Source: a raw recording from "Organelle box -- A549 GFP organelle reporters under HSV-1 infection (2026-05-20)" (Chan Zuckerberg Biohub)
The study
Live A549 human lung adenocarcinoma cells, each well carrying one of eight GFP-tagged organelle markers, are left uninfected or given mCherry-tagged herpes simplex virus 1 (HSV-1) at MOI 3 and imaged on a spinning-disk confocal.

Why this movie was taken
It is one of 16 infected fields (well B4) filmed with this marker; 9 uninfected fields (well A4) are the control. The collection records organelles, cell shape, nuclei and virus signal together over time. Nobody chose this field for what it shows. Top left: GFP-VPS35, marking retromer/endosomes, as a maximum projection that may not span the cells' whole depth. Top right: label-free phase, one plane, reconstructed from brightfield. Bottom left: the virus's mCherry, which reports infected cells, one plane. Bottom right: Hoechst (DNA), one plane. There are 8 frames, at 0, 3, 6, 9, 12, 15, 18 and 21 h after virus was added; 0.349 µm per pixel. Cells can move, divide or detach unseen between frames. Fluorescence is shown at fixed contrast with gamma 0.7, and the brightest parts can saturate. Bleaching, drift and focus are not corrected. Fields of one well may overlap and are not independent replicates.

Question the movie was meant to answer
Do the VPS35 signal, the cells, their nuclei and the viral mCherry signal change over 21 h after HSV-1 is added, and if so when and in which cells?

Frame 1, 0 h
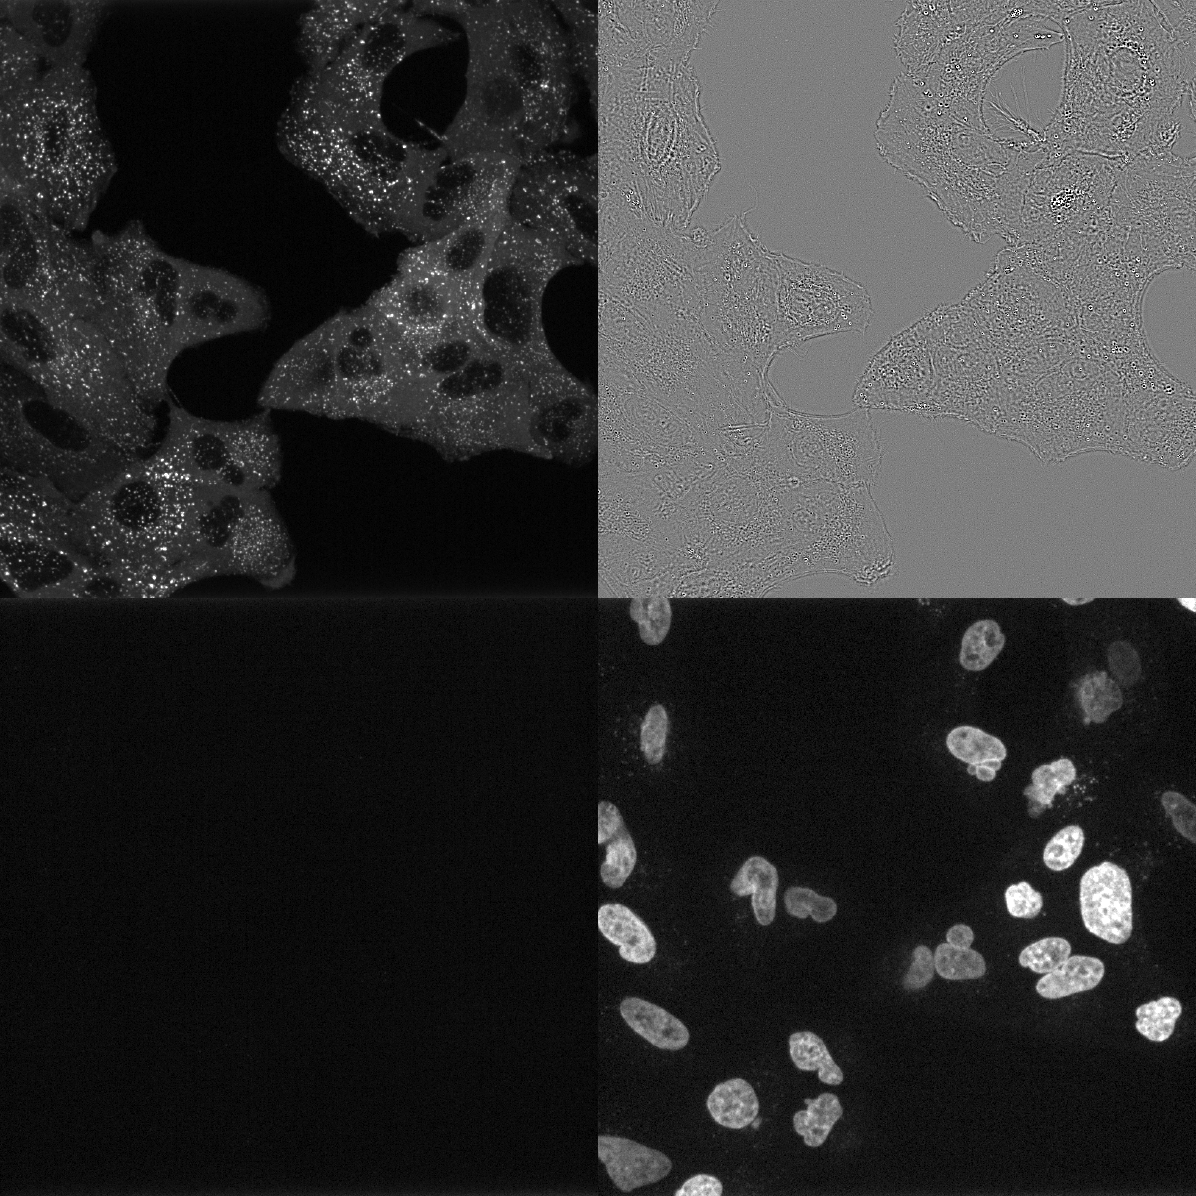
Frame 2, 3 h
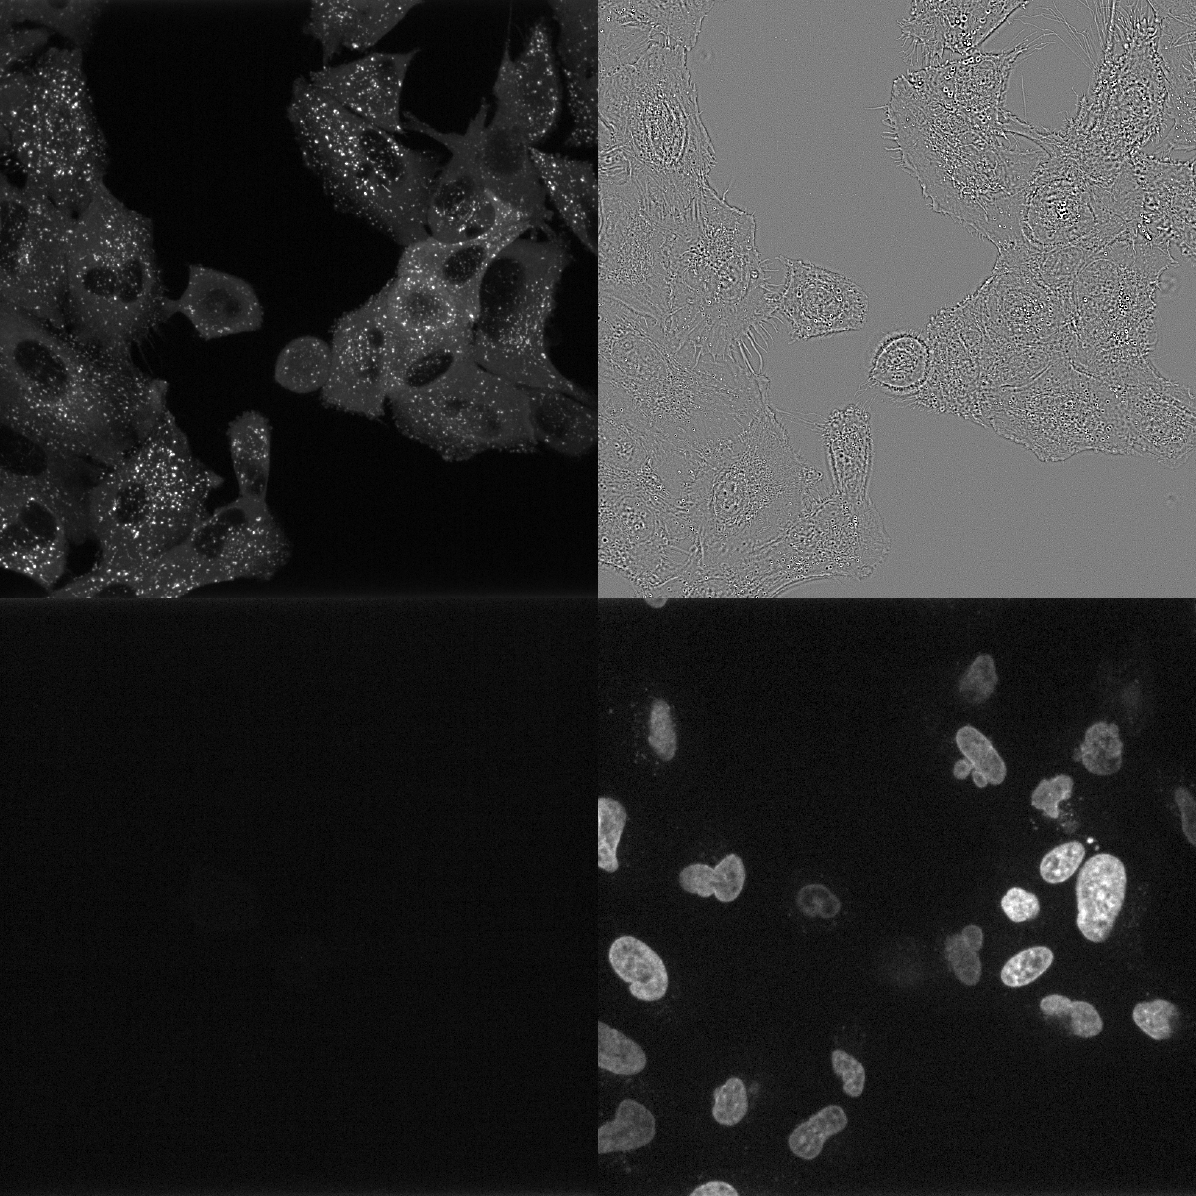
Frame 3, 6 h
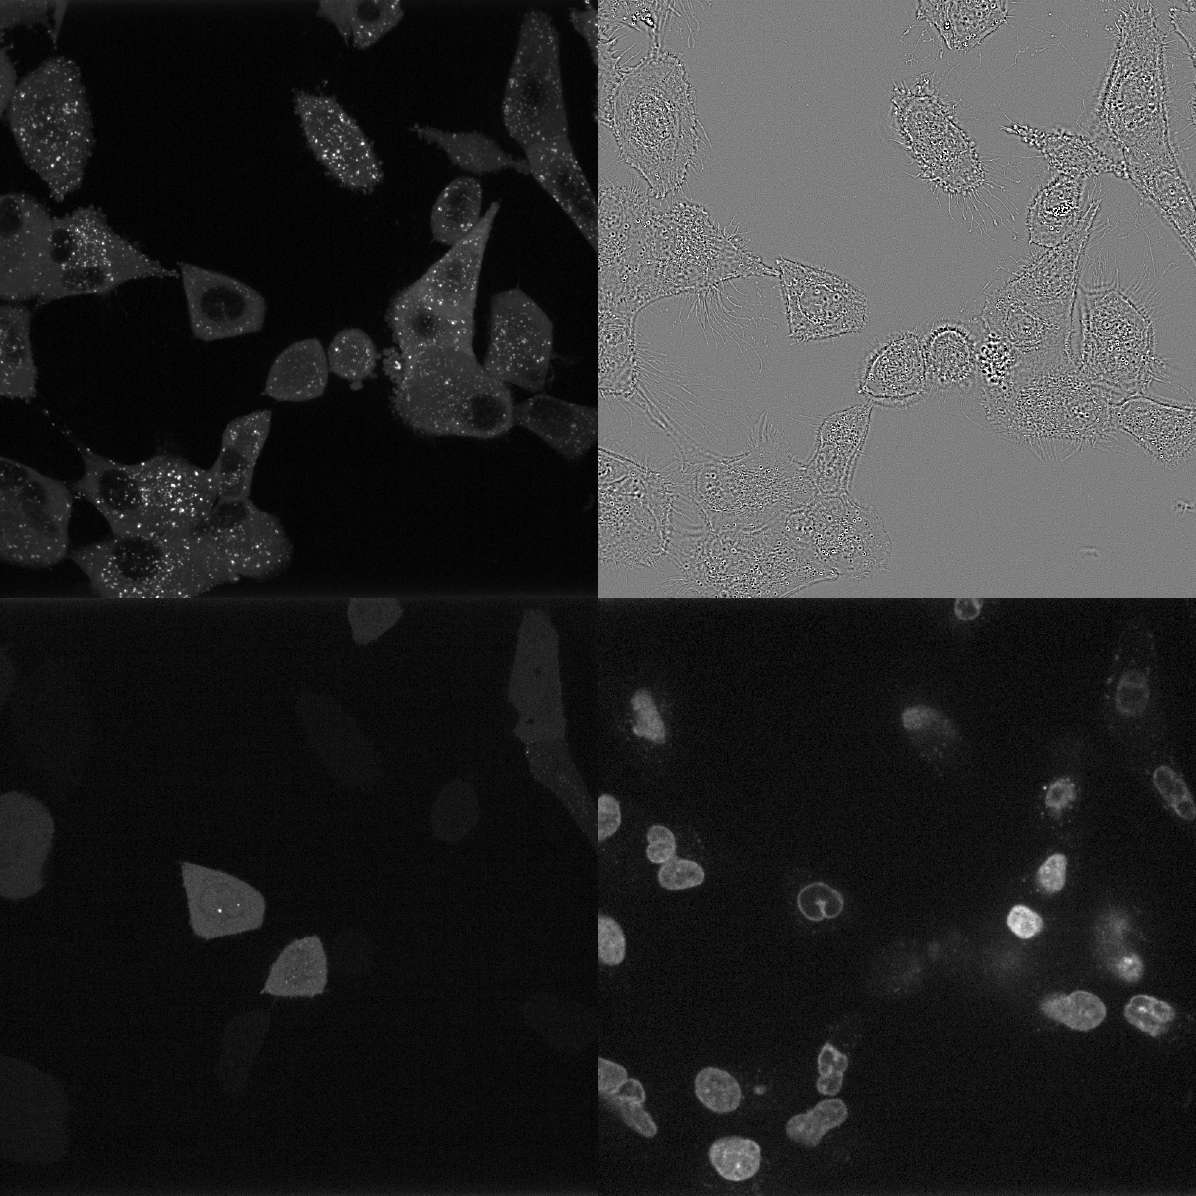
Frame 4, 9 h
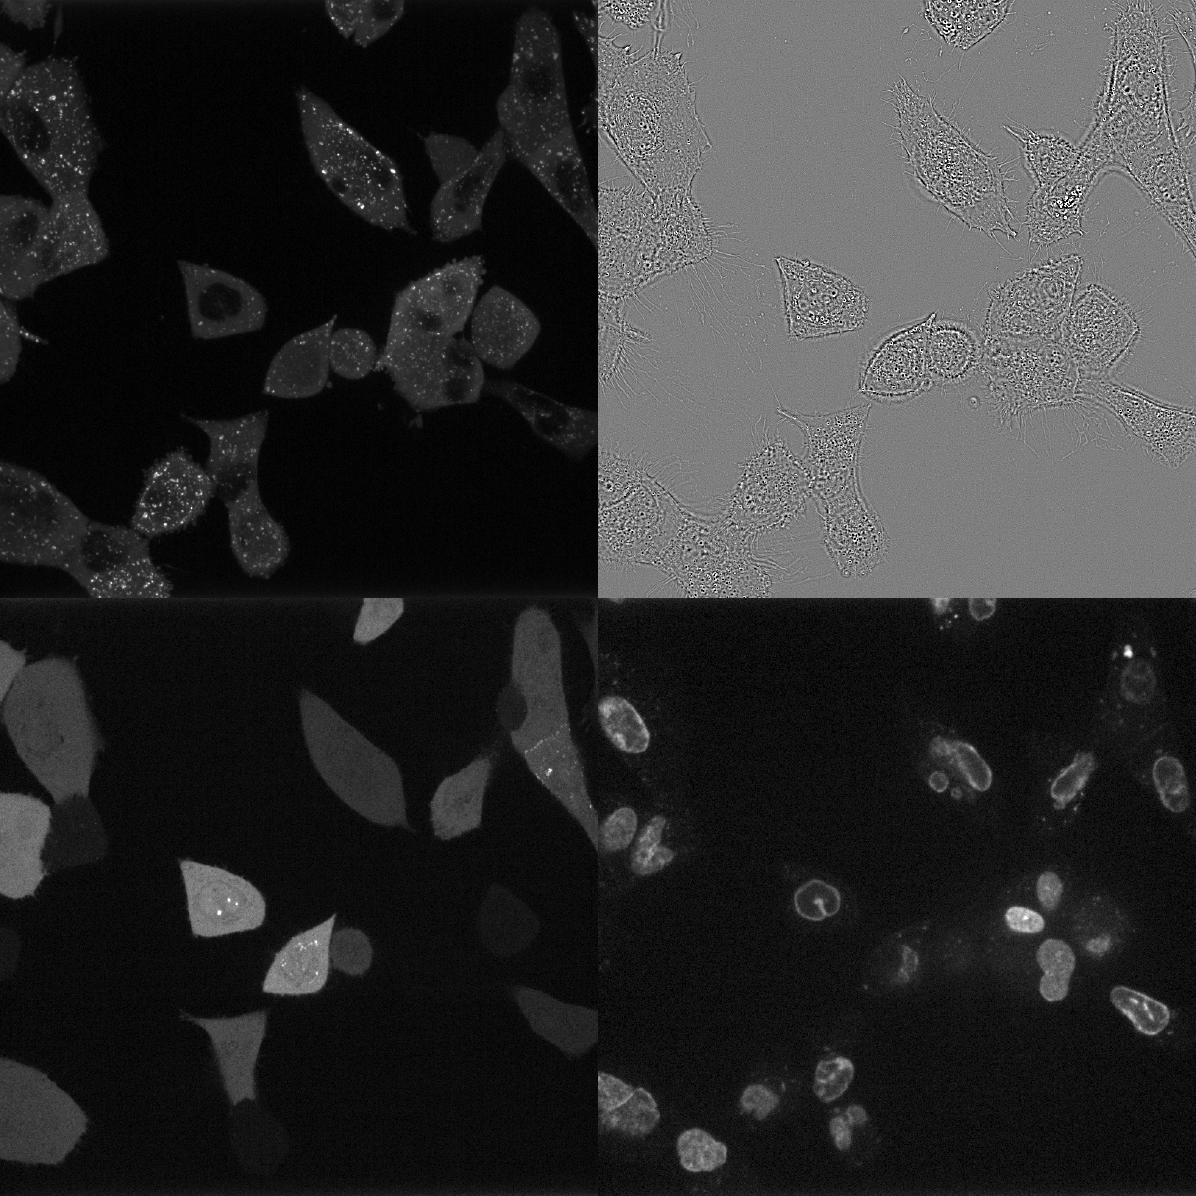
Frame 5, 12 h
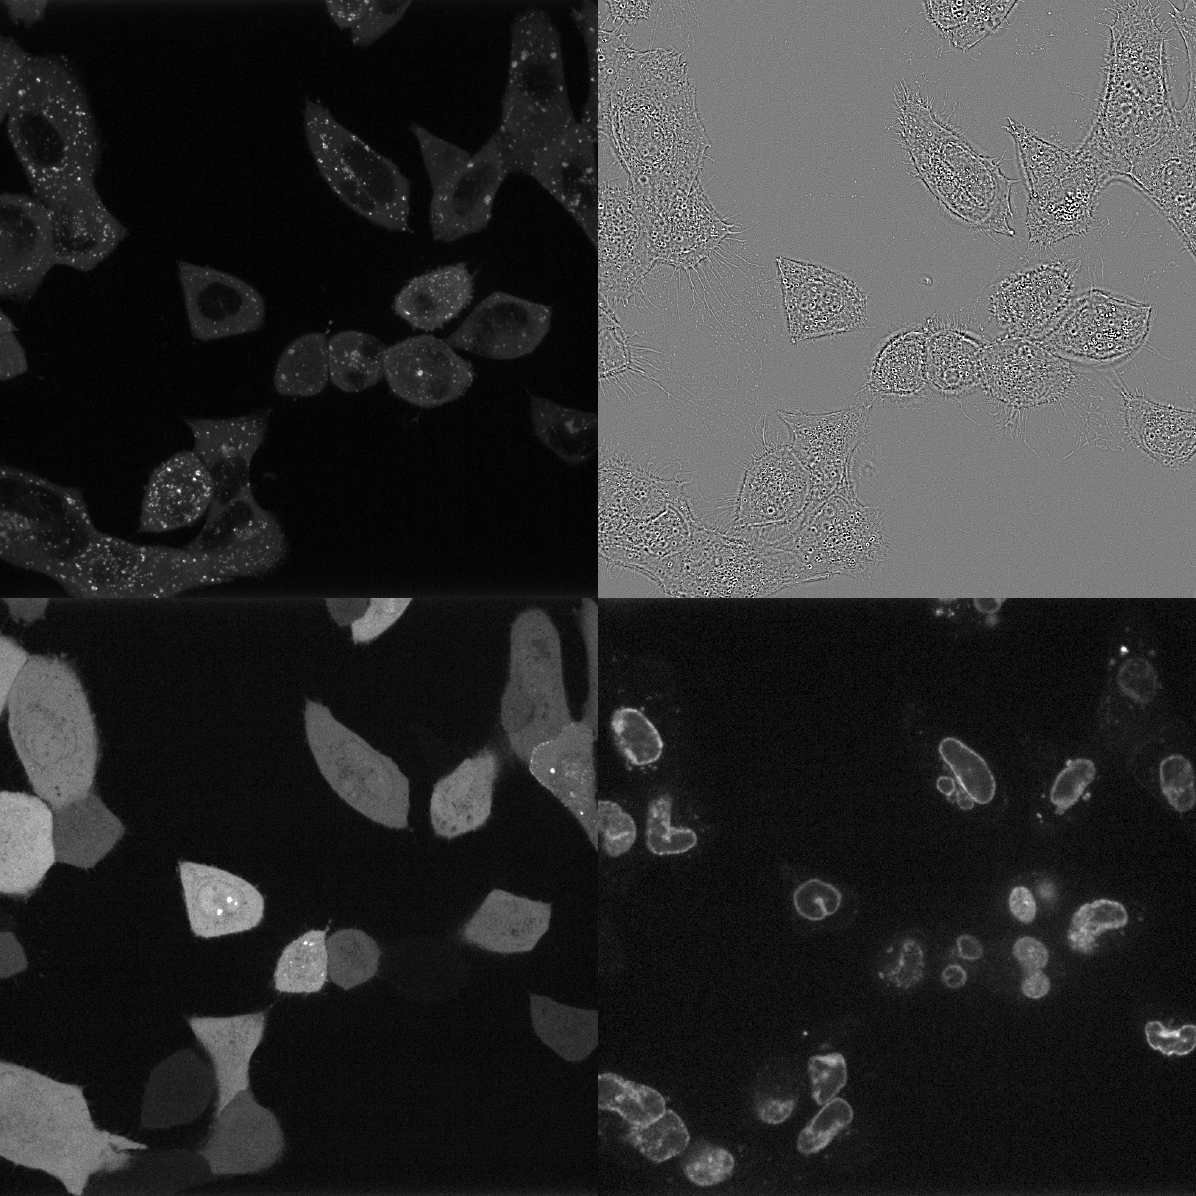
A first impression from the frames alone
Near-synchronous contraction before detectable viral reporter in most cells. The frames show the cells pulling in from about 61% to 54% to 34% cover between 0 and 6 h. At that time mCherry is clear in only two cells and weak or near background in most others. The later rise in mCherry is spread over more than 12 h, so the shape change is much more synchronous than the viral readout. Uninfected fields spread over the same hours. An input tegument protein, an immediate-early product, a component of the virus stock or a signal passed between cells could act on adhesion or the cytoskeleton (inference). The reporter may also be a late or slowly maturing readout.

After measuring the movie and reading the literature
Infected cells shrink, then light up, cell by cell
After herpes virus is added, lung cells pull in mostly within 6 hours, and in four fields all 15 cells that pulled in first were already showing viral red at 6 hours, against 19 of 44 that pulled in next and 4 of 20 still spread, so the shrinking looks staggered and tied to each cell's own infection, running ahead of a slow reporter.

Three tests that would settle the cause could not be run: inactivated virus, virus-free stock, and imaging dense enough for a per-cell lag. One test came out against a simple account: in field B4_8, 4 of 6 cells still spread at 6 h are already red.

Within 6 h of adding HSV-1 the A549 cells of B4_4 give up over 40% of the area they covered (0.63 to 0.37). A threshold scaled to GFP and the GFP-free phase panel both show the drop by 6 h, though phase shows none at 3 h. Three other infected fields contract; two uninfected fields spread.

The contraction is staggered. Of 79 scored cells in four fields, 15 had contracted by 3 h, 44 more by 6 h, and 20 had not. The two red cells noted by the first reader reflect display contrast: 12 of 21 scored cells in B4_4 are above the uninfected limit at 6 h, although in B4_2 and B4_6 most are not.

The order of contraction goes with the order of reddening. All 15 early cells are red at 6 h, against 19 of 44 middle cells and 4 of 20 still spread. Early against middle is firm (p 0.0002), and holds in fields scored blind. Middle against spread is weaker: p 0.002 overall, p 0.15 in the blind fields, and nothing against cells still spread at 9 h.

Contraction does run ahead of measurable mCherry. Only 5 of 15 early cells are red at 3 h. Of 25 contracted cells not red at 6 h, 17 are red at 9 h and 8 are not; among ten late contractors, 7 are not red at 9 h. The lag is therefore variable or longer than a frame in some cells. The 12 h rise is mainly accumulation, since 87-99% of cell area is red by 12 h.

Two alternatives were tested without support: red does not follow local GFP, a rough thickness proxy, and contracted cells without red are no closer to red cells than spread ones.

The best-supported reading, inferred, is ordinary cytopathic retraction timed by each cell's infection, ahead of a slow reporter. Asynchronous reporter onset is published in Vero cells, and rounding with loss of contacts is classical. What is left as new is the pairing of the two orders in A549 cells. A virion-dose effect, or signalling to a few late cells, is not excluded. Everything comes from one infected and one control well, with manual scoring and one-plane mCherry of unstated promoter.

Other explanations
1) Incoming virion proteins acting before new viral synthesis: about 15%. For: contraction can precede detectable reporter by a frame or more. Against: virus was added to all cells together but contraction runs from before 3 h to 9 h. A virion-dose effect setting both timings is not excluded; needs inactivated virus.
2) Stock component or intercellular signal, independent of a cell's own infection: about 10%. For: some cells contract with no detectable red, e.g. B4_4 (170,500) at 9 h, 0.0006. Against: order follows own reporter and no closeness to red cells was found, though that test sees only local signals. No mock-stock well.
3) Handling, phototoxicity or well difference: about 3%. Two control fields spread on the same schedule; order within the well does not fit. One well each.
4) Display, projection or measurement artefact: about 2%. Fixed contrast did create the 'two cells only' impression. The GFP maximum projection could miss thin edges, but phase, one plane and GFP-free, shows the same 6 h drop. One-plane mCherry could favour thick cells, but local GFP did not track it and flat B4_8 cells read 0.02-0.05.

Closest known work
Nearest: PMC5671993 (opened, passages): live mCherry HSV-1 in Vero cells at MOI 5; reporter onset differs by more than 3 h between cells, mostly 100-300 min, from a CMV immediate-early promoter. Same: asynchronous onset at similar MOI. Differs: Vero, cold-synchronised, nuclear reporter, no contraction timing in the passages read. Left as new: only the pairing of contraction order with reporter order in A549.
PMC6249643 (opened, passages): HSV-1-GFP in HeLa at MOI 10, label-free; cytopathic effect from 8-10 h. Differs: sampled at 0 then 8 h on, no per-cell HSV lag in passages read.
PMC10317221 (opened, passages): rounding and broken cell contacts named as the classical HSV-1 effect; a VP22-null virus with little late protein replicates without it. Differs: fibroblasts, about 20 h. It suggests early events alone may not suffice there, which goes against a purely early cause.
PMC5676043 (opened, passages): single-cell HSV-1; few neighbours and fast motion predict reporter expression. Differs: shape as a predictor, not retraction timing.
PMC10374626 (opened, passages): fixed HSV-1 cells incl. A549; subcellular reorganisation in HeLa from 6 h.
PMC2882321 (abstract opening only): ICP0 dismantles microtubules; a candidate mechanism, untested here.

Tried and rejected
GFP dimming, drift and duplicate frames as causes. Thickness bias, tested with a rough GFP proxy: no correlation. Local signal from red neighbours: no difference in distance. 'Two red cells only': display contrast. My own first wording that only two B4_4 cells had contracted by 3 h was wrong: four were scored, and two of these exceed the limit at 3 h. Contraction was scored by eye, not segmented, because touching cells share borders; B4_4 after seeing mCherry, B4_2 after a small view of it, B4_6 and B4_8 before. Ambiguous cells and two B4_2 cells small from the start (both red at 6 h) were left out of the 79. Not possible: fixed lag, causation, other wells.

